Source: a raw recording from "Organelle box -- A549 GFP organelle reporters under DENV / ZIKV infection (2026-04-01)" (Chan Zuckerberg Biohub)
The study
Live A549 human lung adenocarcinoma cells, each well carrying one GFP-tagged organelle marker (SEC61B, TOMM20, EEA1 or CLTA), were imaged in 3D every 6 h on a spinning-disk confocal, either uninfected or after dengue or Zika virus was added, in two replicate wells per condition.

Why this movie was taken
It is one field from dengue well B4 in a collection made to follow organelles and cell shape during infection; nobody chose it for what it shows. Left: GFP-TOMM20 (mitochondrial outer membrane), maximum projection that may not span the cells' whole depth, gamma 0.7, brightest parts may saturate. Right: label-free phase reconstructed from brightfield, one plane of the same field. Four frames, at 0, 6, 12 and 18 h after the first; filming began a few hours after virus was added, exact delay and dose not given. Scale 0.352 µm per pixel, each panel about 210 µm wide. No channel reports which cells are infected. Cells can move, divide or detach unseen between frames. No correction for bleaching, drift or focus. Fields of one well may overlap and are not independent replicates.

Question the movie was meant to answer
In a well given dengue virus, do the mitochondrial network and the cells' number, shape and appearance change over 18 h, and if so how and when?

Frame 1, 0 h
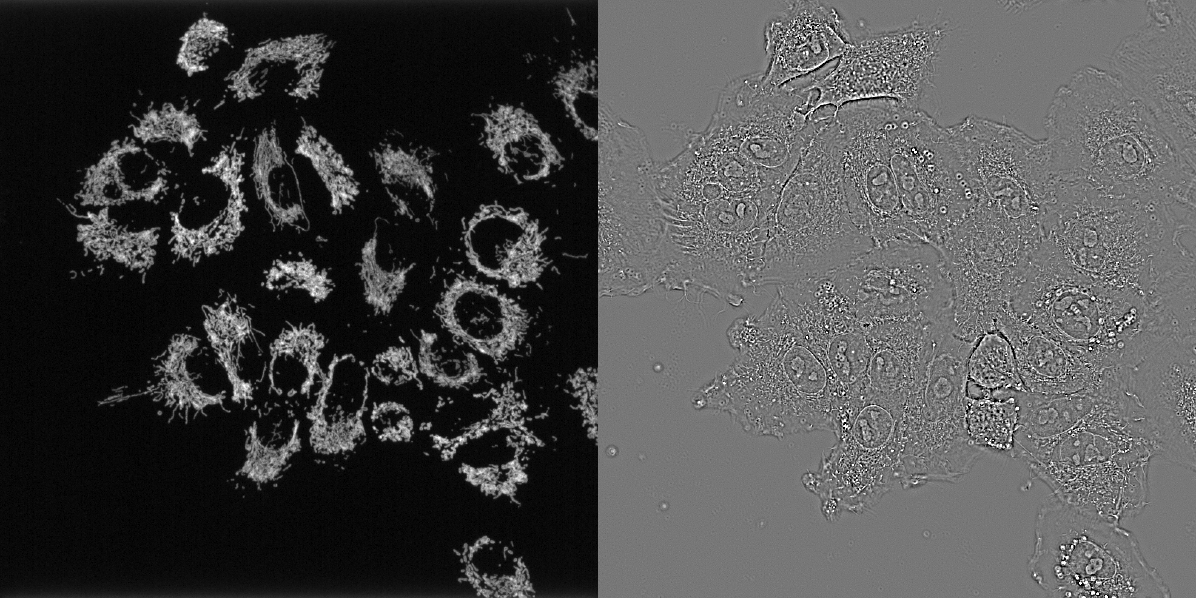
These A549 lung epithelial cells carry GFP on TOMM20, a receptor of the outer-membrane import machinery, so the signal outlines their mitochondria. Mitochondria normally move along microtubules and constantly fuse, through mitofusins and OPA1, and divide, through DRP1; the balance sets whether they look tubular or fragmented. Dengue enters by endocytosis and replicates on ER membranes, which touch mitochondria. Work elsewhere reports both outcomes: elongation when NS4B restrains DRP1, and fragmentation when the viral protease cuts mitofusins. Either could appear here, along with cell loss or rounding.

A few hours after virus addition, the cells look largely healthy. They form a flat, spread island with thin lamellae at its free edges and intact nuclei with clear nucleoli. Most mitochondria cluster around the nucleus as cups or rings of intertwined tubules, and one edge cell sends long tubules out into its periphery. The cells already differ: some hold shorter, clumped mitochondria, and several contain refractile perinuclear granules, possibly lipid droplets or vesicles. Two small, compact neighbours with sharp phase borders hold short, crowded mitochondria; they may be recent daughters or poorly spread cells. Nothing identifies infected cells, and with infection probably early, this variety could simply be the culture's own baseline.

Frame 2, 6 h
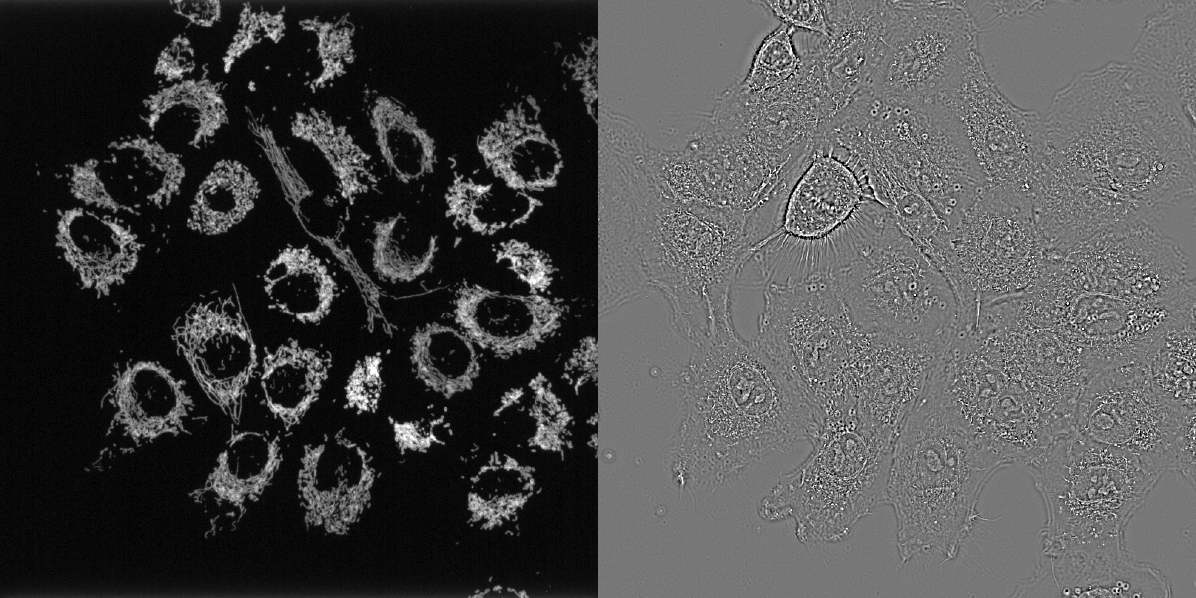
Over these six hours the cells mostly move and change shape, with no shared mitochondrial response. The island stays populated and spread, with about as many cells as before or slightly more, and most keep tubular mitochondria around the nucleus.

One cell has rounded up, leaving retraction fibres anchored to the substrate, and its mitochondria are short pieces ringing a dark centre. This probably reflects mitosis, when CDK1 activates DRP1-driven fission, though no chromosomes are resolved; stress or infection could also make a cell retract. Beside it, a stretched cell carries long parallel mitochondria, probably aligned along microtubules by its shape, so this needn't be virus-driven hyperfusion.

The two compact neighbours have lost their sharp phase borders, which suggests that they spread. Near their former site, two cells hold bright clumps of short mitochondria, but the six-hour gap leaves their identity uncertain. Such isolated differences neither reveal nor exclude infection.

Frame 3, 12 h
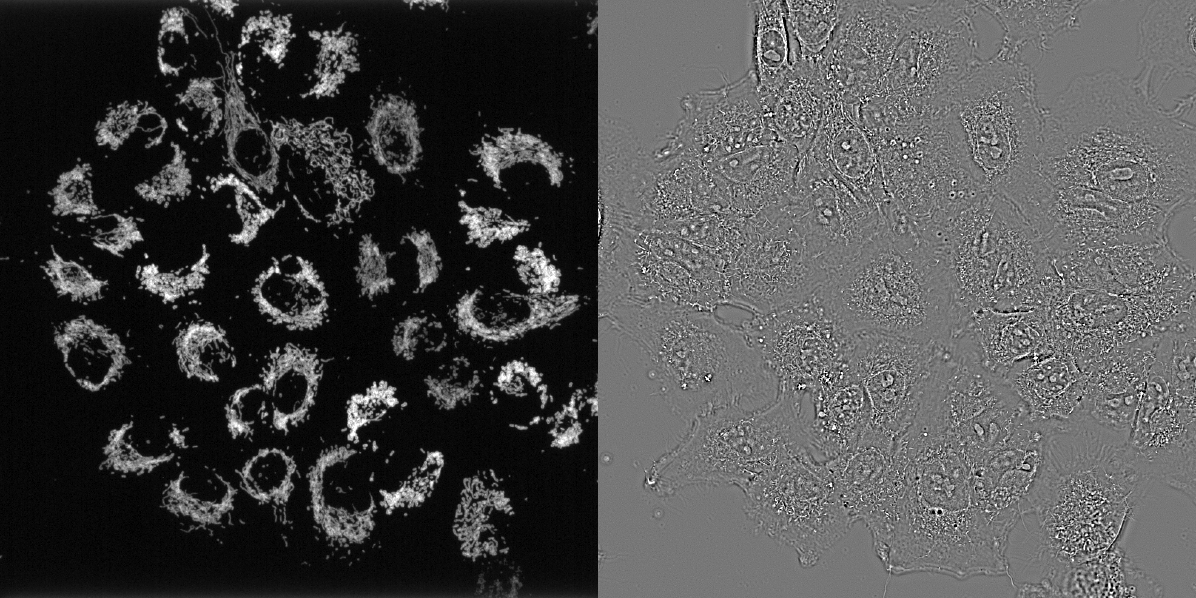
The culture is growing rather than dying: the field now holds clearly more mitochondrial masses, and the flat island covers more of the free substrate. Division probably accounts for most of the increase, though cells could also have migrated in. Two places where one network lay at 6 h now hold two smaller ones. One pair is equally dim and a sharp border separates its cells, as expected of daughters sharing inherited mitochondria. In the other, total signal is similar but one network is brighter, and two nuclei lie in the gap with no visible border, so these could be sisters or one binucleate cell. Flat cells occupy the rounded cell's site, which fits completed mitosis better than death, although its daughters cannot be picked out.

Near the top, one cell sends long tubules outward. Its neighbour, probably the vesicle-bearing cell that held crowded, short mitochondria here at 6 h, now has long, loosely curling tubules; spreading, reduced fission or infection could each do this. Elsewhere fewer networks close into rings than at 6 h, and many mitochondria are short rods. Crowding or recent division could explain this; virus-driven fission is possible but unproven. A cell recognisable by a small mitochondria-free pocket beside its nucleus keeps its perinuclear ring, so change is not uniform.

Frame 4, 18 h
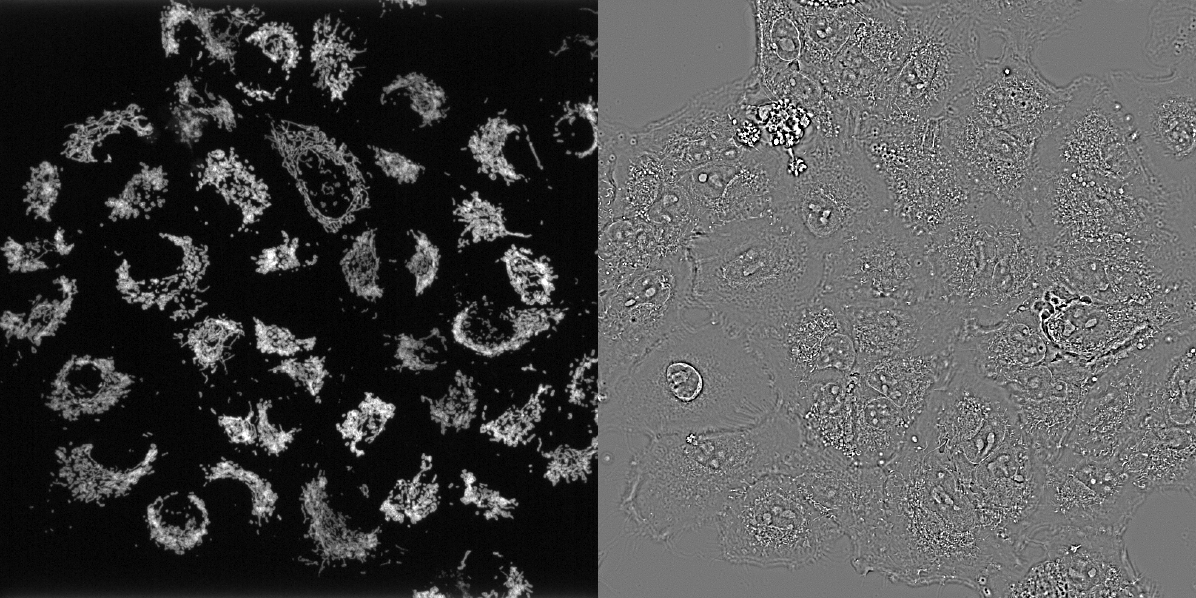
The culture still grows, but now shows the first clear sign of cell death. Near the top of the island lie clusters of refractile blebs carrying only a faint GFP haze, most likely an apoptotic cell breaking up; infection or ordinary turnover could be responsible. The tubular network beneath is about as bright as the one there at 12 h, and a nucleus with nucleoli lies beside it, so it probably belongs to a living cell under the debris. Toward the right edge, one cell has a sharp, blebbed border, perhaps retracting; its mitochondria form the same open crescent as at 12 h. On the left, a very flat cell has a rounded, sharply outlined nucleus about 13 µm across, within its neighbours' size range. Early mitosis or injury could explain the outline, while its mitochondria remain arranged around it.

Both pairs of networks persist side by side, and somewhat more networks are present, so division or immigration outpaces loss. The pocket-marked ring can no longer be identified.

Several cells hold more separated, bead-like mitochondria, suggesting local fission or swelling; one is probably the cell that held a compact, bright mass at the rounded cell's former site at 12 h. Others remain tubular, including the loose, elongated network. Uninfected wells of this experiment also contain dying cells, blebbed borders and beaded mitochondria, so neither this mixture nor the death can be assigned to dengue.

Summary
Mitochondria in these TOMM20-labelled A549 cells are carried along microtubules and reshaped by fusion and fission, so their form reflects cell shape, division, stress and possibly infection. At 0 h the cells formed a flat island, most with tubular mitochondria around the nucleus. By 6 h one cell had rounded up with short mitochondria, probably for mitosis, while a stretched neighbour held long parallel tubules. By 12 h flat cells occupied the rounded cell's site, two single networks had apparently been replaced by pairs, and one cell had probably exchanged crowded, short mitochondria for long, loose tubules. Both pairs persisted at 18 h, when one cell had probably died by blebbing and another had a retracted, blebbed border. Distinct mitochondrial masses rose from roughly 26 to 30, 37 and 42, a rough count by eye that includes edge fragments, while cells spread from about 71% to 90% of the field. Division probably supplied much of this gain, with migration contributing, as the island became more crowded.

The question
Partly. The movie shows change but cannot tie it to dengue. Cell number rises across all four frames, most clearly at 12 and 18 h, and cells stay mostly flat and attached. Widespread rounding or loss is absent; one probable death appears at 18 h. Closed perinuclear rings are most common at 6 h and scarcer afterwards, and several cells hold beaded mitochondria at 18 h, but others remain tubular, so neither general fragmentation nor general elongation occurs. Two uninfected fields from the same experiment behave similarly: cells spread to fill the field (about 78% to 97%), some round up with retraction fibres, divide or die, and the one with usable GFP shows crescents and beaded mitochondria at 18 h. Growth, crowding and division could therefore explain much of this. Without an infection marker or known dose, and with so few fields, a viral effect in some cells can be neither shown nor excluded.

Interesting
1. The two likely daughter pairs differ. One is equally dim with a clear border between its cells; the other has two nuclei close together without a visible border and unequal brightness, so it may be sisters or one binucleate cell. Kinship is fairly likely for the first and open for the second, since division was not seen. Imaging every 10 minutes with a membrane marker would decide.

2. Near the top, a loose network of long, separated tubules occupies almost the same place at 12 and 18 h. Position, nearby refractile vesicles and total signal suggest the same cell held crowded, short mitochondria at 0 and 6 h, so its network probably lengthened or loosened between 6 and 12 h. It could reflect reduced fission, cell spreading or infection. Identity is moderately certain, cause unknown. Fixing the field and staining for NS3 or double-stranded RNA, with phospho-DRP1, would help separate these.

3. Closed rings were few at 0 h, peaked at 6 h and fell by 12 h, and another field of this well showed few at 12 h but many again at 18 h, so crescents do not simply follow crowding. Mitochondria may gather with microtubules on the centrosome's side, or projection may hide part of each ring. The trend is uncertain. Full-depth 3D stacks with a centrosome marker, in density-matched infected and uninfected wells, would test this.

